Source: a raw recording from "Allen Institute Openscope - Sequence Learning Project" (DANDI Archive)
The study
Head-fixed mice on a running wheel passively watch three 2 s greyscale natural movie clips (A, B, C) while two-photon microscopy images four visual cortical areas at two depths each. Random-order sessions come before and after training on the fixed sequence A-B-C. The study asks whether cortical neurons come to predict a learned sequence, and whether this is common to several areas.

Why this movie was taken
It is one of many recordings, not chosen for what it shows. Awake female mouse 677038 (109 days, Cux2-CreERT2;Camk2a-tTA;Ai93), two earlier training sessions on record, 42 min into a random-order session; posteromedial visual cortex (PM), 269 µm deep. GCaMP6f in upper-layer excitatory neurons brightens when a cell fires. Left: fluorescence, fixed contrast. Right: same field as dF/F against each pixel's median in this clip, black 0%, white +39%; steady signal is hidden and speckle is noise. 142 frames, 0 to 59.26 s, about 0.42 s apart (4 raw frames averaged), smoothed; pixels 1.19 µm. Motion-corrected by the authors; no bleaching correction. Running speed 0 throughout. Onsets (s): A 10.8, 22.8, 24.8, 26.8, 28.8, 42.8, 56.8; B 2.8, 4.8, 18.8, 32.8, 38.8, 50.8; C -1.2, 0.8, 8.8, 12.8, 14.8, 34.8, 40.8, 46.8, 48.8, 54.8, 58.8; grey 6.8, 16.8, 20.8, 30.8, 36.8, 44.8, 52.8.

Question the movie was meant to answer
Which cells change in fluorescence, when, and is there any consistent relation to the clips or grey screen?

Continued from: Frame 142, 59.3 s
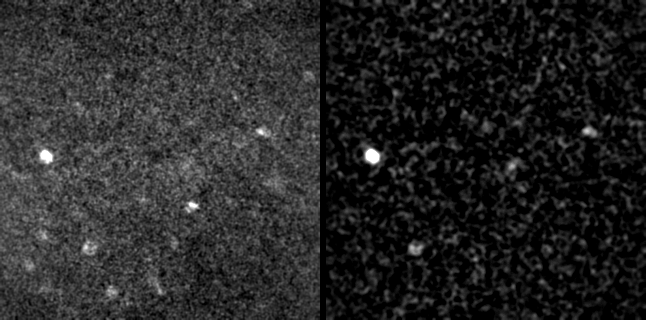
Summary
PM's upper-layer excitatory neurons spiked sparsely over this minute, usually a few cells at a time. Spikes open calcium channels, GCaMP6f binds the calcium and brightens, and the signal fades once firing stops and calcium is cleared.

Three sites were active at 0.0 s during C, and a left-side neuron burst early in B (3.4 s). The neuron above the steadily bright central soma fired late in three A trials (12.2, 26.1, 28.2 s). The compact cell left of it fired early in several C trials (9.2, 35.3, 41.2, 47.1 s). A lower left-side neuron fired in four grey periods (from 7.1, 37.0, 45.4 and 54.2 s). A lower-edge neuron fired in A (23.5 s) and stayed lit from 41.6 to 45.0 s through C, A and into grey. The movie ended with the upper left-side neuron saturated across A and C. With running at zero, locomotion does not explain these changes.

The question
Partly. No cell responded on every trial, and many events (B at 3.4 s, the long lower-edge burst) had no consistent relation to the screen. Four cells did show one, each unreliable but well timed or confined to one stimulus:
- left-centre cell: 1.1 to 1.3 s into C, clearly in three trials (0.0, 36.1, 47.9 s), with no strong event in other stimuli;
- compact cell left of the central soma: 0.3 to 0.5 s into C in five of ten trials sampled (two of them weak), plus two A events;
- cell above the central soma: 1.3 to 1.4 s into A in three of seven trials, and nowhere else;
- lower left-side cell: four of seven blanks, with no comparable rise begun in any clip.

Shuffling the stimulus labels makes each of these uncommon by chance (about 0.05 or below per cell), but some 26 cells were examined. The first two gain most support, because in a training recording of the same field a week earlier the left-centre cell fired 0.9 to 1.4 s into seven of ten C trials and no A or B trial, and the compact cell fired in early C and 0.7 to 1.1 s into A. One random-order minute cannot test learned prediction.

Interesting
1. The left-centre cell kept its preferred moment of C for a week, in fixed and in random order, and here fired in C after grey (47.9 s) as well as after B (36.1 s). That suits a response to the scene itself rather than to the learned B-to-C step. In V1, other work finds such spiking episodes stable in time but variable in gain (PMC8397750). Confidence is moderate. Comparing all C trials of both sessions, sorted by preceding clip, would test it.

2. The lower left-side neuron's grey bursts (7.1, 37.0, 45.4, 54.6 s) could be an off response or recurrent drive released when the image stops. Two ended around the return of a clip. Confidence is low to moderate. Varying grey duration and imaging interneurons would separate these.

3. The diffuse background rose early in B and collapsed in late C every time (19.3, 36.6 s). The same profile appears in two other recordings of this mouse but not in two other mice, it jumps and falls within one 0.4 s sample at some A onsets, and it is nearly as large over the dark vessel as elsewhere. Screen light reaching the detector is the simplest source; lateral movement is excluded, and a neuropil share is not. Shielding the objective, or imaging with the laser off, would settle it.

